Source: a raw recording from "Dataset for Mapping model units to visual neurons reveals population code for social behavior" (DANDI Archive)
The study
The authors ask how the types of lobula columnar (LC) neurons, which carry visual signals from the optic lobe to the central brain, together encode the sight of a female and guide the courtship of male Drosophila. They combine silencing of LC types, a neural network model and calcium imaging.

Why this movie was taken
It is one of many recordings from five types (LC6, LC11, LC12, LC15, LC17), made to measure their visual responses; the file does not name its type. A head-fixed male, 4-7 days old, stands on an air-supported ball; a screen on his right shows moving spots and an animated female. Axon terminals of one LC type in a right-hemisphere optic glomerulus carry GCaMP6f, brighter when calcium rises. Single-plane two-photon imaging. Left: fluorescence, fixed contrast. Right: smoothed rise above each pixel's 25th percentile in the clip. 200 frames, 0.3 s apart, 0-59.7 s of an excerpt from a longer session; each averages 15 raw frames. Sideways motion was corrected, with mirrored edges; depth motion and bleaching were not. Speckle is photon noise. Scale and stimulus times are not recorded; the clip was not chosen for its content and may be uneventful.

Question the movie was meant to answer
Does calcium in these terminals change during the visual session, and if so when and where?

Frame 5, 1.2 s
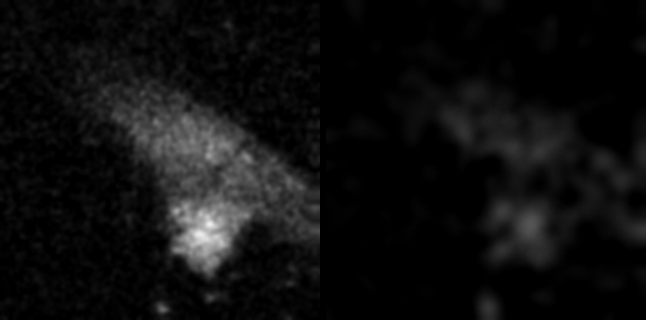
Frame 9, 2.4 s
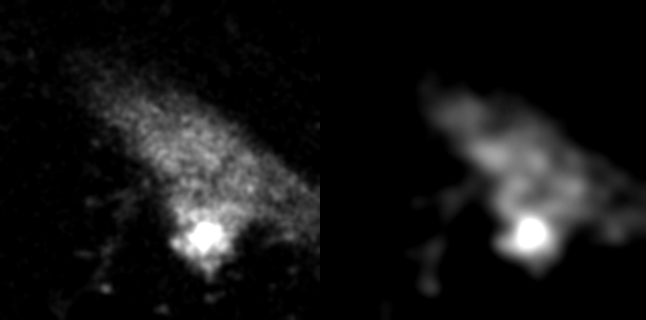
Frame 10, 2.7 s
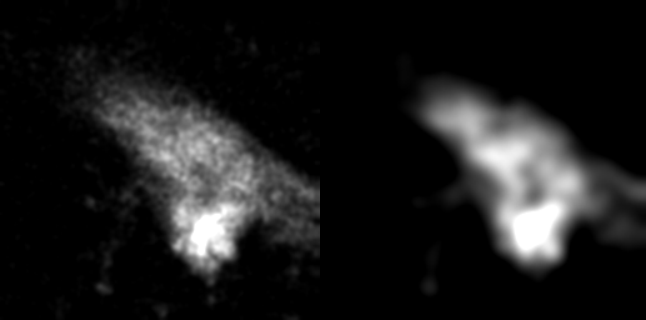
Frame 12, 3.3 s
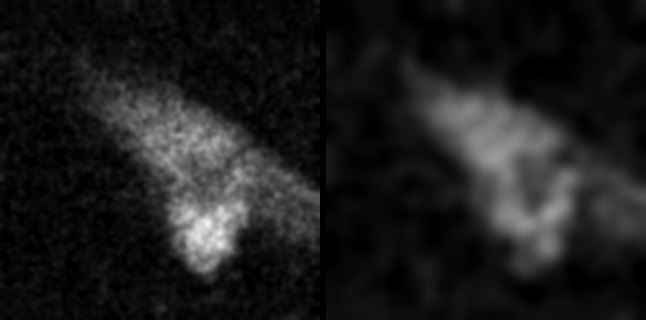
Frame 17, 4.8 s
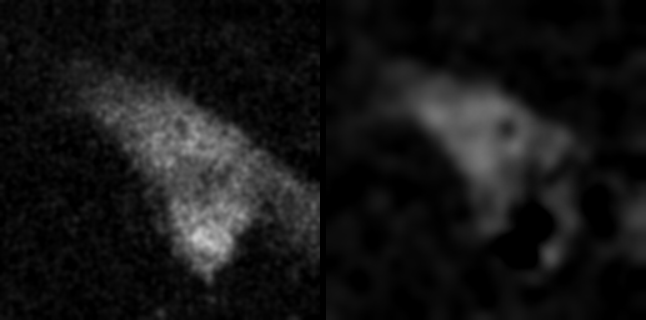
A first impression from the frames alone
Two broad terminal rises build during whole-field darkenings and fall as the light returns. The surroundings darken at about 1.2-3.0 s and 16.2-17.7 s. In both cases the lobe interior climbs while light is being lost and falls as the light comes back. Losing stray light cannot create a rise, and ordinary depth shifts leave the lobe interior unchanged or dimmer. Spike-driven calcium in response to a dark, perhaps large or approaching, stimulus is the likely reading. The two darkenings begin about 15 s apart and last similarly long, as repeats of one stimulus would.

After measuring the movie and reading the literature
Fly visual terminals brighten while the screen darkens
Twice in this minute the stray light around a fly's visual nerve terminals dimmed for about two seconds and the terminals brightened, most likely an expected response to a large dark spot on the screen, although brain movement contributes to the second event and the stimulus log is missing.

Three needed tests could not be run: alignment with the stimulus log, the rest of the session, and LC identity. What follows is confined to 2 events in this movie and 11 clear dimmings in four flies, of which 4 of 11 (2 of 4 flies) bring a rise.

Lobula columnar neurons pool onto one glomerulus per type, and some types respond when a dark object grows. This clip appears to catch two such moments, with the screen leaving its own trace as a loss of stray light.

The dimming is seen clearly. Tissue-free surroundings lose about 10 and then 6 raw units for 1.5-2.1 s, against quiet variation of 0.4, on all sides. Similar dimmings occur in three of five other flies. The Methods describe large black spots on a grey screen. That the dimming is such a spot is inferred.

The terminals brighten both times. Rises of 81 and 63 units are the largest in the clip (elsewhere at most 32), and 0 of 174 time shifts reach the pair. A weaker test, on the mean change around onset, gave 0.045. Lost light cannot add brightness, and averaging or display clipping cannot either.

Depth motion is the serious rival, because this lobe shifts in depth at other times without dimming. In event 1, brightness exceeds that of texture-matched quiet frames by about 80 units, against quiet maxima of 18-24 in five settings. Against this, the lobe was already bright before that dimming, for an unknown reason. In event 2, the first step is depth-like with a residual near zero. A later excess of about 40 units remains, but with a poor texture match. Calcium is therefore likely in event 1 (85%) and less sure in event 2 (70%).

The other flies both support and limit this. In other2 the lobe rises at both dimmings, passes the same depth test, falls while the screen is dark, and rises again as light returns. In other3 (0 of 5) and other6 (0 of 2, with a fall) there is no rise, although both lobes respond strongly at other times. Different LC types could explain this, but that is untested.

The first reader's 'repeats of one stimulus' is not supported: the profiles and spatial order differ. The fall as light returns is coincident, not shown to be caused by it. Dimming and expansion cannot be separated.

The nearest opened paper, PMC5293491, shows LC6 and LC16 responding to dark looming and, less, to matched darkening; PMC7744102 agrees for LC6, and source captions indicate that such responses are plotted. Nothing firm is left as new. The background trace may serve as a crude marker of large dark stimuli.

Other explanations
1. Depth motion alone, perhaps evoked by the stimulus. For: event 2 starts with a depth-like map, and texture match is poor at frames 57 and 59; similar jumps at about 30, 39 and 47 s occur without dimming. Against: event 1 keeps a normal or better texture match (0 to +2.8 SD in most settings) while residuals reach +79 to +81; the 12 poorly matched quiet frames have residuals of -21 to +6, not positive ones. A bright plane not otherwise visited is not excluded. About 12% for event 1, 28% for event 2.
2. Optical, detector or display artefact of the light change. Against: lost light lowers pixels; lobes stay flat or fall at 7 dimmings in two other flies. About 2%.
3. Chance overlap with other activity. For: bright lobe before event 1. Against: 0 of 174 shifts, though only two events. About 5%.
4. Dimming alone rather than expanding edges drives the cells: not separable here; LC6 responds to both, less to darkening.
5. 'Repeats of one stimulus': not supported. Profiles and spatial order differ here, and the interval is about 12 s in other2; different members of a randomly ordered spot set fit better. 'Fall as the light returns' is true in timing but not shown as cause; other2 falls in darkness.

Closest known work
Nearest: PMC5293491 (Wu et al. 2016; opened, passages): LC6 and LC16 glomeruli respond to dark looming discs, little to bright ones, and moderately to luminance-matched darkening. Same: glomerular calcium rise to dark expansion or dimming. Differs: logged, slower stimuli and named types. Left as new: nothing firm; only this unlabelled example.
PMC7744102 (Morimoto et al. 2020; opened, passages): LC6 responds to dark looming, darkening alone and an edge annulus. Same and differs as above.
PMC11136655 (source; opened): five LC types and these spots, reported as repeat averages.
PMC7899518 (not opened; search result): subtraction of stray light in multiphoton imaging; related to the background effect only.

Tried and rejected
PCA residual with four quiet-frame modes: event residual norms up to 1382 and 893 against 414 +/- 22, but the second mode is tip-dominated and may contain calcium, so the texture test was preferred. First shift test on mean change from pre-onset gave 0.045 in main, 0.006 in other2, 0.62 in other3 and 1.0 in other6; onset-to-peak with far shifts was then used for main and other2, a choice made after seeing the first result. Texture test repeated with five settings after review: event 1 and the late part of event 2 hold, event 2 texture match is poor. Bright frames have less relative noise, which can itself raise texture match in event 1.
Could processing make it? Averaging 15 raw frames blurs timing to 0.3 s but cannot create a rise; the background floor clips the dimming but not the lobe; 615 pixels are saturated at frame 10, which would understate the rise; rigid registration cannot brighten an interior average this much (inference). The single plane does allow depth shifts, and the excerpt hides what preceded frame 1.
LC type was not guessed from shape. Searches returned no further open paper on the remaining LC types.

